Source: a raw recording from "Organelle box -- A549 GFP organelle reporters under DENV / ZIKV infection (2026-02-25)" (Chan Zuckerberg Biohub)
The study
Live A549 human lung adenocarcinoma cells, each well carrying one GFP-tagged organelle marker, were imaged in 3D every 6 h on a spinning-disk confocal, in two uninfected wells, a Dengue-virus well and a Zika-virus well. With this marker there are 9 Dengue, 9 Zika and 17 uninfected fields.

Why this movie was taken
It is one of the Dengue fields (well C4) of a collection made to follow organelle reporters and cell shape over time with and without virus; it was not chosen for what it shows. Left: GFP-tagged ATP1B3, a plasma-membrane marker, as a maximum projection that may not span the cells' whole depth (gamma 0.7, fixed contrast; the brightest parts can saturate). Right: one plane of label-free phase, reconstructed from brightfield. 0.352 µm per pixel. Four frames, at 0, 6, 12 and 18 h after the first; filming began a few hours after virus was added, dose not given. No channel reports which cells are infected. Cells can move, divide or detach unseen between frames. Bleaching, drift and focus are uncorrected. Fields of one well may overlap and are not independent replicates.

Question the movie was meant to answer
In a Dengue-virus-exposed well, do the distribution or brightness of the ATP1B3 signal, or the cells' shape, number and appearance in phase, change over 18 h, and if so in which cells and when?

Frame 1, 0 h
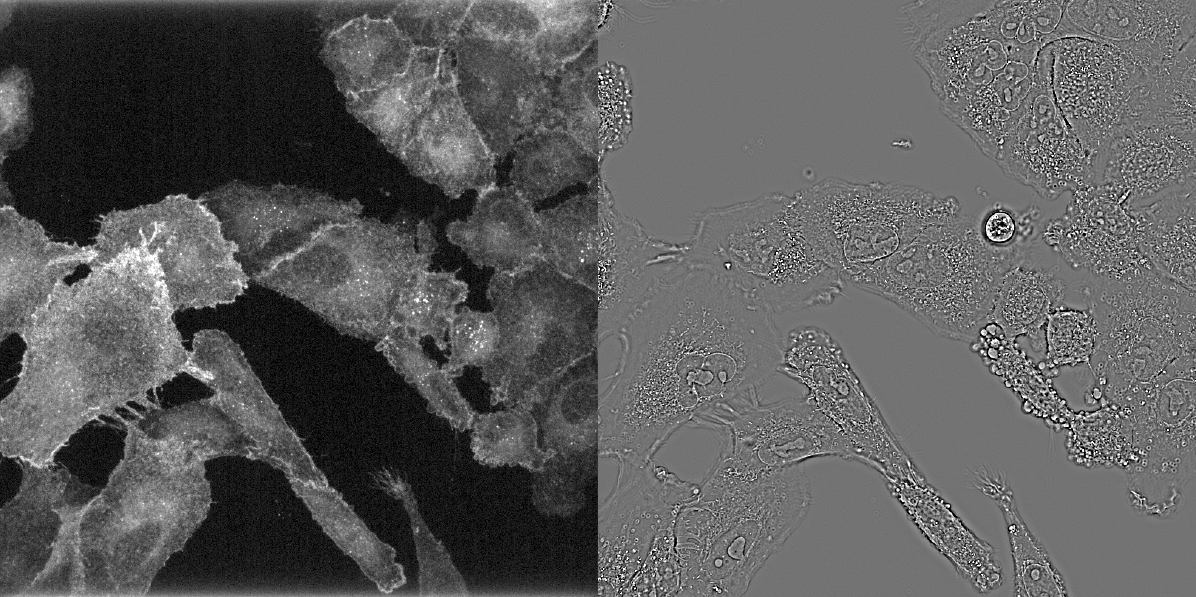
These A549 lung epithelial cells carry GFP on ATP1B3, the β3 subunit of the Na,K-ATPase. The β subunit pairs with a catalytic α subunit in the ER, which lets the pump leave for the cell surface. There it trades three sodium ions for two potassium ions per ATP, sustaining ion gradients and cell volume. Dengue virus enters by endocytosis and replicates on remodelled ER membranes, and its particles leave through the secretory route the pump also uses. The movie can therefore ask whether pump delivery, surface shape or survival changes, although nothing marks the infected cells.

The cells now form loose islands with open substrate between them. Most are well spread, with clear nuclei and nucleoli in phase. ATP1B3 covers their surfaces and brightens along contacts and ruffled edges, where membranes overlap or fold; fine protrusions, or retraction fibres, bridge neighbours. Scattered puncta are probably endosomes or other trafficking compartments. Brightness differs between neighbours, plausibly through unequal expression or cell thickness.

Some cells already look stressed: several small ones beside the right-hand island are granular with bubbly, bleb-like margins, and one rounded, refractile body lacks obvious ATP1B3 signal, so is probably dead or detached. Ordinary culture death could explain both as well as Dengue.

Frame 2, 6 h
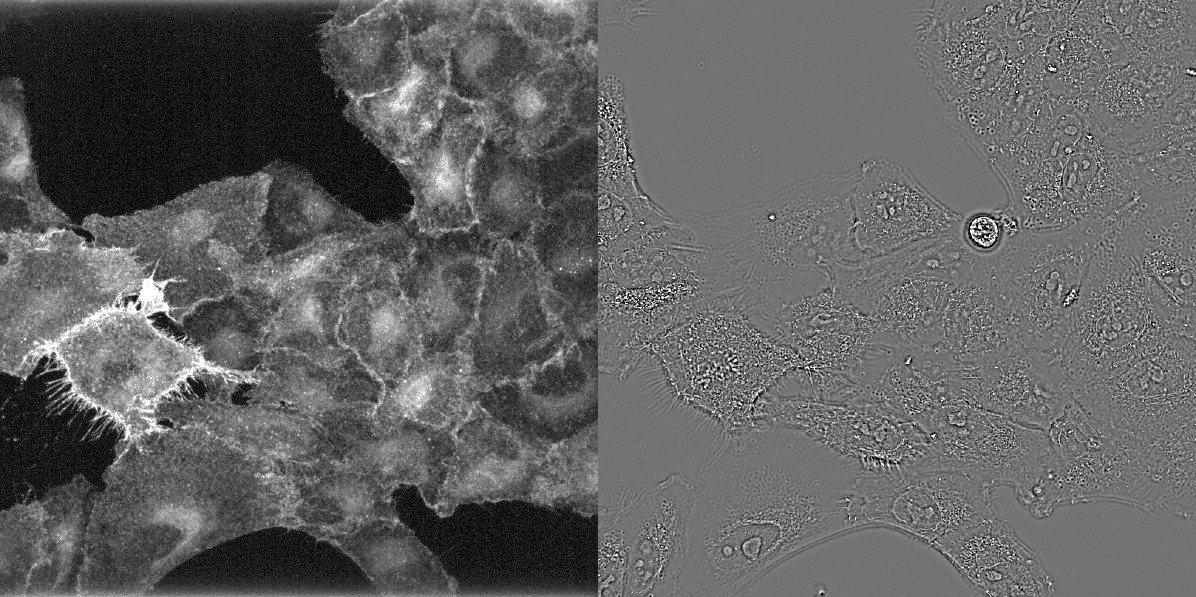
The A549 cells have spread and moved together, turning separate islands into a nearly continuous sheet. Cells now fill most of the central gap, and thin ATP1B3-lined contacts run between them; migration and spreading would suffice, though unseen divisions may have added cells. The granular, bleb-edged cells are no longer recognisable and flat cells occupy their place, so my stress reading is weakened: they may have respread, although detachment cannot be excluded. The rounded, refractile body persists.

One cell on the left, probably the large spread cell seen before, has gone the other way. It has contracted, leaving ATP1B3-rich retraction fibres still anchored around it, and its bright margin probably reflects folded, crowded membrane more than new pump. Migration, approaching mitosis, stress or infection could each cause this.

Many cells also show a brighter central ATP1B3 patch. This may be pump in the ER or Golgi, or upper membrane over the nucleus captured at a different focus, so it is not evidence of blocked delivery.

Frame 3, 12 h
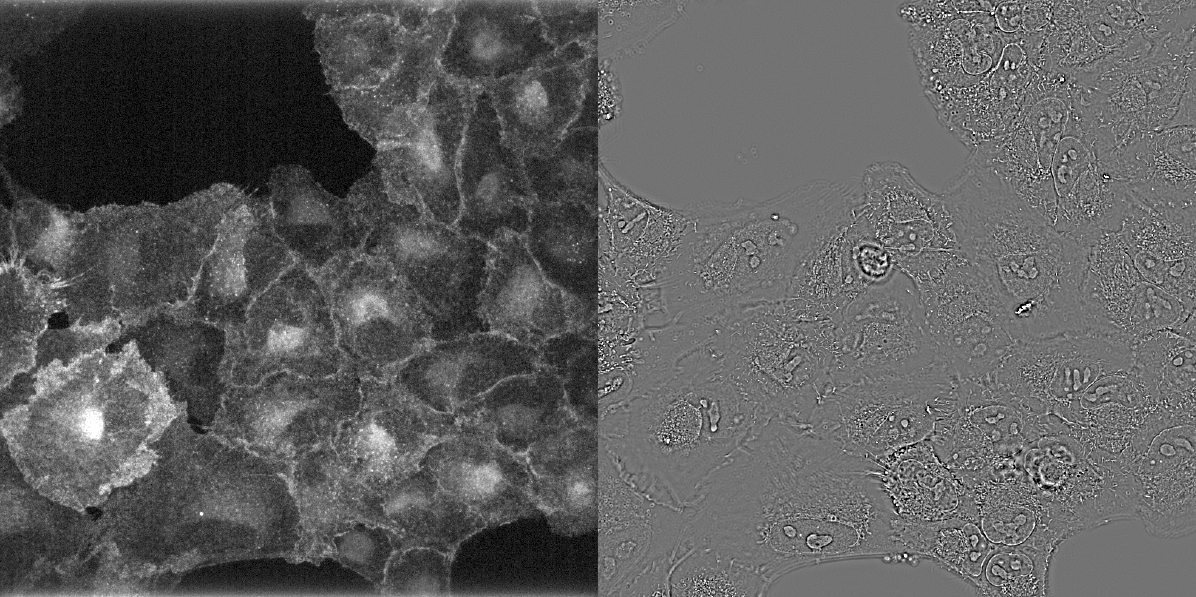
The A549 cells now carry less ATP1B3 signal, although they keep spreading. The typical signal over cells is about 23% lower than at 6 h, with contacts and cell surfaces both dimmer. Uninfected fields imaged on the same schedule change by 5% or less over this interval, so bleaching alone is a poor explanation; thinner cells, captured depth or less pump could contribute. ATP1B3 still lines the contacts.

The contracted cell has probably respread rather than died. At about its former position, a similarly bright cell extends broad ATP1B3-rich lamellae over its neighbours and has lost its fringe of retraction fibres. Brief contraction during migration fits this best; an unseen division or replacement remains possible.

This cell and at least five others have a compact ATP1B3 patch beside the nucleus, over granule-rich cytoplasm. That favours a Golgi or other perinuclear membrane pool over upper membrane covering the nucleus. Uninfected cells show similar pools, so they are not a sign of Dengue in themselves, and greater synthesis or slower export could each enlarge them.

One rounded, refractile body on the sheet is possibly the earlier one displaced. A second, ragged body has fragments beside it, so a cell has probably died there, and one cell near the lower edge is densely granular. Death remains local.

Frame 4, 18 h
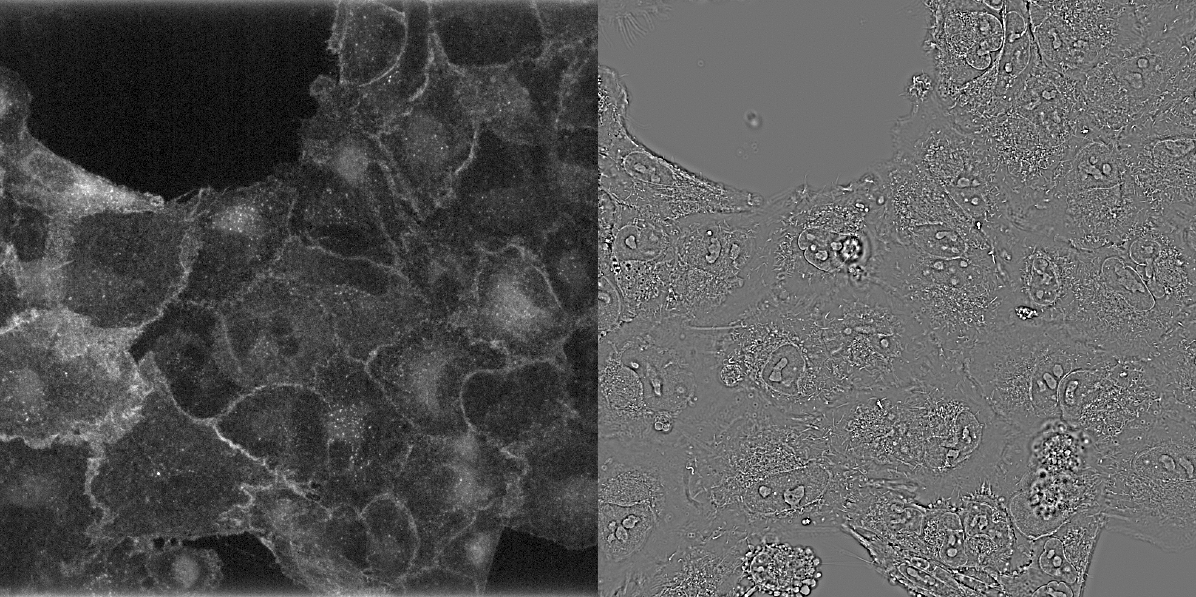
ATP1B3 signal falls across the whole sheet. Typical signal over cells is about 30% lower than at 12 h and 46% lower than at 6 h, and contacts dim nearly as much as the surface between them, although they remain sharply lined. Summed signal also falls while cells cover more ground, so spreading or moving pump from a Golgi pool to the contacts would not be enough. Two other fields of this Dengue well dim by about 30–35% from 6 to 18 h, whereas three uninfected fields stay within 10%, which argues against bleaching alone. Less pump made, or more removed, is a plausible cause: in A549 cells infected with Dengue-2, ATP1B3 in nuclear extracts had halved by 28 h (PMC3966871), and host translation is repressed (PMC5225315). A focus or depth difference in this single well remains possible, and nothing shows which cells are infected.

Perinuclear patches dim with the rest. The bright cell has lost most of its patch and some cells now show scattered puncta, probably vesicles, but several keep a patch at least twice their surroundings. Progressive retention is therefore not supported.

A few cells appear to die. Fragmented, bleb-like clusters sit where the ragged body was, and another granular, blebbed cell at the lower edge still has ATP1B3 signal. This looks like apoptosis, in which caspase-driven actomyosin contraction breaks the surface into blebs; crowding, culture loss or Dengue could trigger it. Most neighbours stay flat with clear nuclei, and the bright cell keeps its lamellae.

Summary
Na,K-ATPase needs its β subunit, here GFP-tagged ATP1B3, to leave the ER and reach the surface, where the pump maintains the sodium and potassium gradients that control cell volume. At 0 h, the A549 cells formed loose islands with ATP1B3 over their surfaces and along contacts. By 6 h, they had spread into a nearly continuous sheet, while one bright cell had contracted and left ATP1B3-rich retraction fibres. Probably the same cell had respread by 12 h, extending broad lamellae over its neighbours. Central ATP1B3 patches were conspicuous at 6 h and more compact at 12 h, when several lay beside nuclei, probably in Golgi or another internal membrane pool. ATP1B3 signal then fell across the sheet: by about 23% from 6 to 12 h and 46% by 18 h. Contacts, surfaces and patches all dimmed, though contacts stayed lined and several patches persisted. One body was already fragmenting at 12 h, and blebbed clusters and another blebbed cell at 18 h suggested local apoptosis, while most of the sheet stayed flat.

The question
Yes, with limits on cause. ATP1B3 brightness falls in nearly the whole sheet after 6 h. Two other fields of this Dengue well also dim, by about 30–35% from 6 to 18 h, while three uninfected fields stay within 10%. The loss therefore goes with the Dengue well and is not explained by bleaching alone, but this is one well, and a focus or depth difference remains possible. Distribution changes less: perinuclear patches sharpen at 12 h, then dim with the rest, and uninfected cells have similar patches. Islands merge by 6 h, and one cell contracts and has probably respread by 12 h. ATP1B3-covered area rises from about 70% to 89%; uninfected fields also fill in, and I did not count cells. Stressed-looking cells at 0 h and a few probable deaths at 12 and 18 h are not widespread damage, and uninfected fields also contain some rounded or blebbed cells. Infected cells are unmarked, so no single cell's change can be assigned to Dengue.

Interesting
1. ATP1B3 is lost from surfaces, contacts and patches together, in Dengue fields but not in the uninfected fields compared. Infection could reduce pump synthesis or speed its removal: in Dengue-2-infected A549 cells, ATP1B3 in nuclear extracts had halved by 28 h (PMC3966871), and host translation is repressed (PMC5225315). I am confident of the dimming, and only moderately of a link to infection. Dengue antigen staining with full-depth stacks in replicate wells, plus pulse-chase labelling of tagged ATP1B3, would test it.

2. The bright cell contracts at 6 h to under half its visible spread area, and a similarly bright cell has spread over its neighbours by 12 h. Surface pump may be folded and kept during contraction, then reused for spreading. Identity is probable and the mechanism is a guess. Imaging every few minutes with a nuclear marker would separate migration from division, and photoconvertible ATP1B3 would separate old pump from new.

3. A rounded, refractile body, possibly the one present from 0 h, sits on the sheet at 12 h and beside a nucleus at 18 h. A neighbour may be engulfing a dead cell, but simple adhesion is equally possible. Confidence is low. Vertical sections with pH-sensitive corpse labelling would distinguish them, and Dengue antigen staining would show whether the body was infected.

